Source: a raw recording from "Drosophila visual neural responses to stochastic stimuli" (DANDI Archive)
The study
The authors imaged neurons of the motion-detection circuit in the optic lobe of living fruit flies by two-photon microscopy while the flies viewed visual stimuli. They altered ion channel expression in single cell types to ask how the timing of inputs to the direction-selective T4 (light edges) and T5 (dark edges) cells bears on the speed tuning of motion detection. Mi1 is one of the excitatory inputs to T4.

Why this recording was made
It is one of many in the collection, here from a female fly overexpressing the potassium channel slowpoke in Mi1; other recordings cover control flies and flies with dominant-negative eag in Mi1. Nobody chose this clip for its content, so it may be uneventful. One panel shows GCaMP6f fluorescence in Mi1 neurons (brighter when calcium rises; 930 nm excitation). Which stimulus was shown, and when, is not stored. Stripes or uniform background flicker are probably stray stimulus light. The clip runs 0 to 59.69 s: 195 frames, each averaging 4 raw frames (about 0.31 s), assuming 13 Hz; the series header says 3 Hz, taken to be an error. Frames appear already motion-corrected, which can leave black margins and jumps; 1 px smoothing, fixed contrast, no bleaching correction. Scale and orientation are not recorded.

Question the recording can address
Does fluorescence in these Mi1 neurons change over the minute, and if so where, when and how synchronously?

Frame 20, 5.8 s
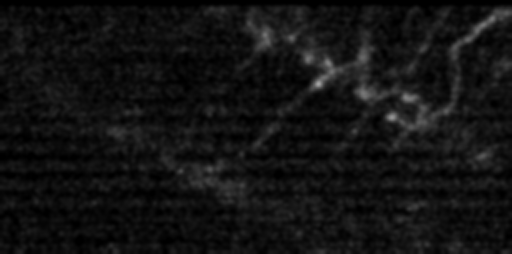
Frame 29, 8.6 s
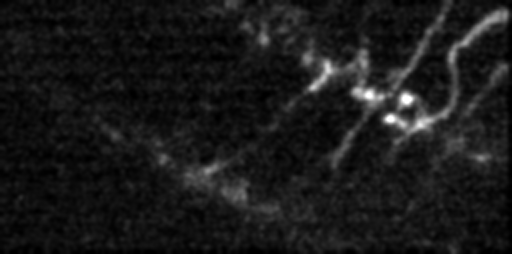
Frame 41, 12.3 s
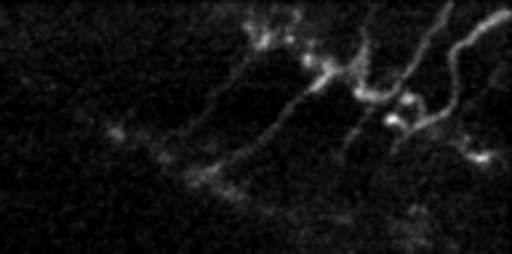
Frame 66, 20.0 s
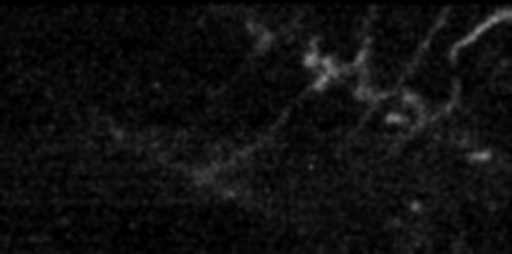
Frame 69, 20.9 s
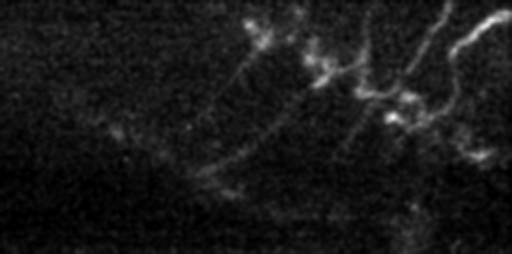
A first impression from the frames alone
Neighbouring neurites of one cell type follow the same 10 s display cycle with opposite sign. Seen: in all six cycles the isolated swelling falls around stripe onset and recovers when the stripes stop, while the winding shaft and boutons tend to do the reverse (compare 25.5-28.9 s, 37.2-40.0 s, 50.8-54.5 s and 56.6 s). Established: Mi1 is a fairly uniform ON cell type, so sustained opposite signs in neighbours under one display are not the simplest expectation. Inference: receptive fields at different positions, an inhibitory surround, or one neurite moving into focus as another leaves. The bright swelling briefly coexists with bright boutons near 40.0 and 50.2 s, so they do not simply toggle. The notes report a similar 10 s period and both signs in a control fly and in another slowpoke fly, so this is not evidence of a slowpoke effect.

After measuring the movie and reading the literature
Neighbouring Mi1 processes: same fast, opposite slow responses
In a living fly, neighbouring processes of one visual neuron type brighten together with fast light changes, yet when the flicker gives way to about five seconds of constant total light one dims by half while another brightens.

The stimulus log, receptive-field maps and a structural marker are missing, so what follows establishes a pattern, not its cause.

Mi1 is usually treated as a uniform ON neuron, one per column. Here two neighbouring structures treat one display oppositely on a slow time scale. The swelling falls at 6 of 6 stripe onsets and rises at 5 of 5 offsets. The shaft and lower bouton rise at 6 of 6 onsets and fall at 4 of 5 offsets, so they oppose the swelling at 10 of 11 transitions. The boutons do so weakly (frame-by-frame r -0.20 and -0.34), and another column, at terminal 320, has no clear cycle.

The framing needs correcting. Stripes coincide with nearly constant total light; without them luminance fluctuates about three times more, at a similar mean. The stripes fit projector refresh near 180 Hz. "Stripe onset" is thus probably the end of flicker.

Nor is the fast response opposite. Swelling and lower bouton both follow luminance as ON cells (p 0.001 each); the shaft itself does so only weakly (p 0.039, bead 0.051). Over six movies, 94 image tiles rise and 98 fall in constant light, and 178 of these 192 are fast ON, none fast OFF; 131 more show no clear slow cycle. Tiles are not cells. Both slow signs are clear in main and three of five other flies, including the control; one slowpoke fly is nearly one-signed and one ambiguous.

Could processing produce it? Averaging four frames blurs the fast response but cannot create 5 s steps of two signs. Frames arrived already registered, and main shows a 0.3-0.4 px epoch-locked shift, so focus is not fully excluded; profile widths of swelling and shaft barely change and the bead has no step. Saturation clips the bouton, shrinking its rise. One minute was excerpted, six cycles.

The favoured cause, at about 55%, is receptive-field position with differing ON drive and suppression. The main rival is an unseen spatial pattern in the constant-light epochs: columns stay correlated and the swelling does not quieten then.

The source paper could not be opened. The nearest known result is opposite-polarity lamina ROIs with off-screen receptive fields; what remains new is the shared fast polarity with opposite slow levels, in Mi1. Contrast normalisation in Mi1 offers a mechanism. I judge it a real, moderately interesting case of a known kind.

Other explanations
1. A spatial pattern of constant total light (grating, bars) in the "steady" epochs, exciting some columns only: about 28%. For: stray light reports only summed light; activity does not quieten and columns remain correlated. Against: little repeatable structure between epochs (r -0.07 to 0.28), which a random pattern would also give. Not excluded.

2. Focus change locked to the display: about 8%. For: single plane; main shifts by 0.3-0.4 px in y between epoch types, 15983032 by 0.5 px in x. Against: amplitude changes 2.7-fold (swelling) and 1.5-fold (shaft) with sigma 3.94 v 3.86 and 3.19 v 3.20, although bouton widths change by about 8%, where saturation also acts; distant parts of a column co-vary; the bead shows no step. Decisive test (red marker, z-stack) not possible.

3. Receptive field wholly off screen with inverted response: about 5%. For: reported in lamina neurons. Against: the fast response should invert as well, and no tile with a slow sign is fast OFF (0 of 192).

4. Stray light or background subtraction: about 2%. Dim pixels follow luminance weakly (0.03-0.11, not zero), so a little of the fast ON signal may be residual light; it cannot give two slow signs.

5. Drift or bleaching: about 1%. A late upward trend exists in shaft and terminals, but drift would not alternate over six cycles.

Other or mixed: about 1%.

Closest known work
Nearest: PMC8967382 (opened, passages). A minority of lamina-neuron ROIs respond with opposite polarity because their receptive fields lie off screen, and are discarded. Same: opposite signs within one cell type. Left as new here: Mi1, and opposite slow level with the same fast ON polarity.

PMC10256145 (opened, passages): contrast normalisation in Mi1; a dynamic surround suppresses and reshapes responses. Same cell and indicator, possible mechanism. Differs: centred local stimuli, pooled cells; no sign split in the passages read.

PMC6823504 (opened, passages): Mi1 under full-field binary flicker at about 13 Hz imaging. Differs: voltage and glutamate, fast filters.

PMC13211874 (opened, passages): C2 feedback suppresses Mi1; transient plus plateau to full-field light. Possible mechanism.

PMC10882054 (opened, passages): variable function within one columnar type, Tm9.

PMC6079023 (opened, passages): Mi1 calcium can fall below rest.

PMC8371135 (opened, passages): contrast-opponent T5 inputs; different phenomenon.

PMC7485980 (opened, passages): L2 calcium; not relevant to the sign split.

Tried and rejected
- Quarter-cycle shift as a null: it scored clearly lower in main, control and 15982876, but as high or higher in parts of 15983032, 15982658 and 15983245, because responses lag. Not a fair null there; replaced by comparing periods.
- Requiring every connected component to keep one sign in all cycles (up/down of total): main 0/4 of 9, control 3/1 of 13, 15983032 0/1 of 18, 15982876 0/12 of 16, 15982658 4/4 of 12, 15983245 5/4 of 17. By this strict test only three movies have both signs and main has no "up" component; components merge columns.
- Tile test counts any peak outside 1-6 s after steady onset as "down", so peaks at 0-1 s, common in 15983032, are misplaced.
- Opposite fast polarity: not found.
- Frozen noise: luminance r between epochs -0.04 to 0.17.
- Steady epochs silencing shared activity: not found.
- Slowpoke effect: not supported; both signs occur in control and eag-DN flies.

